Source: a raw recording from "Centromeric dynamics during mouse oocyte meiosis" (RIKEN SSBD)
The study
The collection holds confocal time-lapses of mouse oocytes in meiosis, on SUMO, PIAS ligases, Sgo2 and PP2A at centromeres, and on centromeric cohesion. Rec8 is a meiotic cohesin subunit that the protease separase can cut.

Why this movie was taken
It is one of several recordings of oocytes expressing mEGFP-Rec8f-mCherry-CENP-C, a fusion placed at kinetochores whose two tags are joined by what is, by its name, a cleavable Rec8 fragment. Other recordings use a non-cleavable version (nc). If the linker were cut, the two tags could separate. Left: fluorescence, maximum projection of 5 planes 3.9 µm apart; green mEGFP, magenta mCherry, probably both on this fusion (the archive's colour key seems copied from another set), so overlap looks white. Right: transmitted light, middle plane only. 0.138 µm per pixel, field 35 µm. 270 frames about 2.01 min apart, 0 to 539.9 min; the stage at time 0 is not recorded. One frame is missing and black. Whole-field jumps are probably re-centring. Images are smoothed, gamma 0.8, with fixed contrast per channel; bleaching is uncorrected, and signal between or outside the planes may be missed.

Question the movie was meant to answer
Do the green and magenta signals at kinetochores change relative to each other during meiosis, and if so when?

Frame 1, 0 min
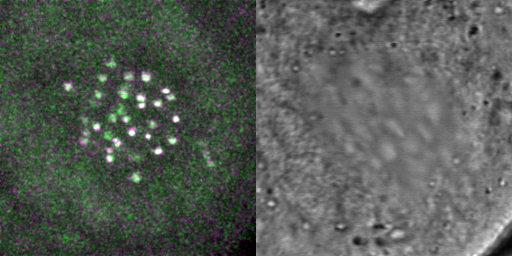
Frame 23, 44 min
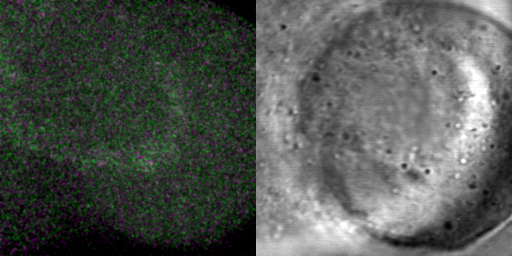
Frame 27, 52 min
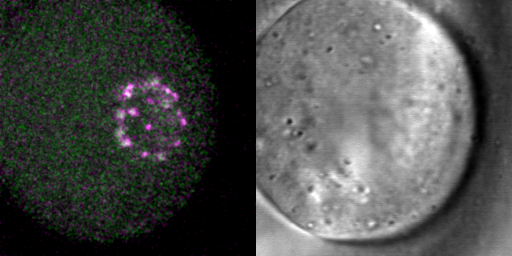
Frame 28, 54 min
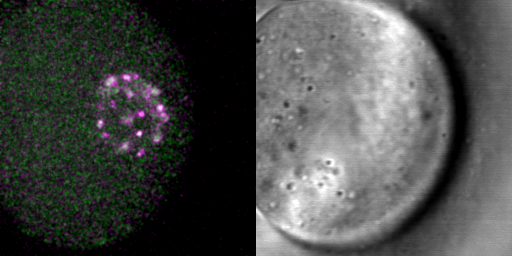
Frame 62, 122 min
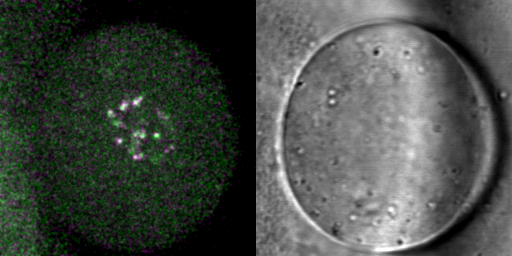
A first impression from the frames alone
A kinetochore-tethered Rec8 fragment appears to be cut where centromeric Rec8 should be protected, leaving a residual uncut fraction. Frames: the shared mEGFP:mCherry ratio is steady through 26 min, about 0.7 of its start at 28 min and a little under half at about 50 min. Established: Sgo2-PP2A protects centromeric Rec8 until meiosis II. In the frames, oocyte chromosomes later stay in one group to 419 min, consistent with sister cohesion being kept. Inference: protection may not reach the CENP-C position, or this fragment may not need the phosphorylation that PP2A removes. The mEGFP left at 50 min could be a protected pool, new fusion or unfinished cleavage. The sensor could therefore map how far protection extends.

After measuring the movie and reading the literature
Kinetochore Rec8 reporter is cut at anaphase I
In three mouse eggs, a piece of the cohesin protein Rec8 tied to kinetochores lost much of its outer green tag within minutes around the first chromosome separation, while a non-cuttable version in two eggs did not, which is how a separase reporter should behave and does not by itself show where natural protection of Rec8 ends.

First, what is untested: no movie in the set offered removes separase, Sgo2 or PP2A, changes Rec8 phosphorylation, or moves the linker. The data cannot say how far protection extends.

Separase opens cohesin by cutting Rec8. In meiosis I it should clear chromosome arms while Sgo2-PP2A spares Rec8 near centromeres. Here a Rec8 piece joins mEGFP to an mCherry tag fixed to CENP-C, so cutting should turn kinetochores from white to magenta.

They do turn. In L13 the mEGFP:mCherry ratio is 0.89 at 26 min, 0.67 at 28 min, when two sets are first apart, 0.51 at 32 min and 0.46 at about 48-58 min. Both sets change. Green halves while mCherry drops by about a quarter. Clipped pixels excluded, the fall remains.

The step is in 3 of 4 cleavable oocytes and 0 of 2 non-cleavable ones. Separating sets are seen at the step in two of the three; in the third anaphase is inferred. The fourth was not seen to divide; it shows only a slow slide as both colours dim, which warns that depths are approximate. One nc oocyte dips briefly from 0.82 to 0.74, and nc baselines are short. In 0210 L12, detection on green shows no fall, probably because it then picks unrelated specks; magenta kinetochores are plain by eye. Maximum projection of widely spaced planes adds scatter and spoils L13 frames 20-24, but should not make a colour step that depends on the linker.

So linker-dependent separation of the tags at anaphase I is seen; cutting by separase is a strong inference.

The rest of the claim is weaker. An overexpressed fragment on CENP-C is not a cohesin ring, so its cutting need not mark where protection ends. The premise also needs correcting: endogenous core-centromere REC8 is reported to be cleaved in meiosis I while some pericentromeric REC8 persists, with SGOL2 delaying the core loss until after telophase I. The sensor appears to fall sooner, but comparing it with fixed endogenous protein is only suggestive.

The residue is real, about 30-50% of the start, and the ratio recovers in about 1-1.5 h. In 0224 L12 mCherry falls as green returns. Incomplete cutting plus replacement fits; a protected pool is not excluded.

The record has no results. Files are named Fig. S4A, probably of Ding et al. 2018, not opened. Mouse-oocyte separase sensors, including a Rec8 version, are in print. The observation is sound but is the designed readout. A useful test would follow this step with and without Sgo2, on CENP-C and on the inner centromere.

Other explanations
1. Bleaching: about 0.01. Against: step at anaphase, later recovery under continued imaging, no step in nc oocytes. The slow slide in undivided L4 may be bleaching, or the dim-spot bias of the measure, and is not a step.

2. Focus, clipping, projection or spot selection: about 0.03 for the step. Against: it survives unclipped pixels and all three detection rules, and nc oocytes lack it. These do affect its depth: L4 reads down to 0.69 without a step as its spots dim, so the minima are approximate.

3. The sensor mirrors endogenous core-centromere Rec8 cutting: about 0.2 as the reason for being cut here. For: that pool is lost in meiosis I. Against: SGOL2 is reported to delay its loss until after telophase I.

4. A kinase at CENP-C (for example Plk1 with Meikin) overrides PP2A: about 0.1; untested.

5. Residual green is an Sgo2-PP2A-protected pool: about 0.12. Against: recovery to the starting ratio and differing residues. Green and mCherry correlate across spots (rho 0.60-0.72), but focus alone can cause that, so it does not exclude a protected pool.

6. nc controls differ for another reason, such as their chromatin-wide signal: about 0.03.

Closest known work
Nearest opened: PMC12017502 (passages): H2B-mCherry-Scc1-eGFP sensor in mouse oocytes; green leaves and mCherry stays on cutting, and a Rec8 sensor is cut with the same timing. Same principle and outcome; differs in anchor (H2B on chromosomes, here CENP-C). What is left as new is only the kinetochore position and the size of the residue, both probably in the unopened source figure.

PMC8629431 (opened, passages): endogenous core-centromere REC8 is cleaved during meiosis I while some pericentromeric REC8 is kept; SGOL2 delays the core loss until after telophase I; proposes Plk1-Meikin at CENP-C. Same question; differs in fixed endogenous protein and timing.

PMC12436617 (opened, passages): Scc1 sensor cut at anaphase I, uncut without separase.

PMC9656630 (opened, passages): review; Rec8 sensor phosphomutants show S482, an Aurora B/C site, is needed for cutting (original, Nikalayevich 2022, not opened). Part of the proposed phospho test is thus in print.

PMC8013787 (opened, passages): background on Rec8 protection; no sensor result used.

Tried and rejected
Noise-scaled detection admitted specks in dark frames and pulled the ratio towards 1 (frames 28-39 read 0.8-0.95); replaced by fixed thresholds, after which those frames read about 0.55-0.6. 

mCherry detection is biased down for dim spots and green detection up. In 0210 L12 green detection showed no fall (1.43, 1.28, 1.64 across the step): with green at kinetochores nearly gone it picks mainly other green specks, so it is not usable there; this measurement goes against the claim on its face. Two-channel detection was not run on that movie, though the colour change is visible. 

A protected kinetochore subclass was sought in per-spot ratios: 10/50/90 percentiles 0.12/0.46/0.81 in L13, too noisy to decide. 

nc movies begin within about 10 min of anaphase I (L5 at its onset), so baselines are short; nc fusion later spreads over chromatin, unexplained here.

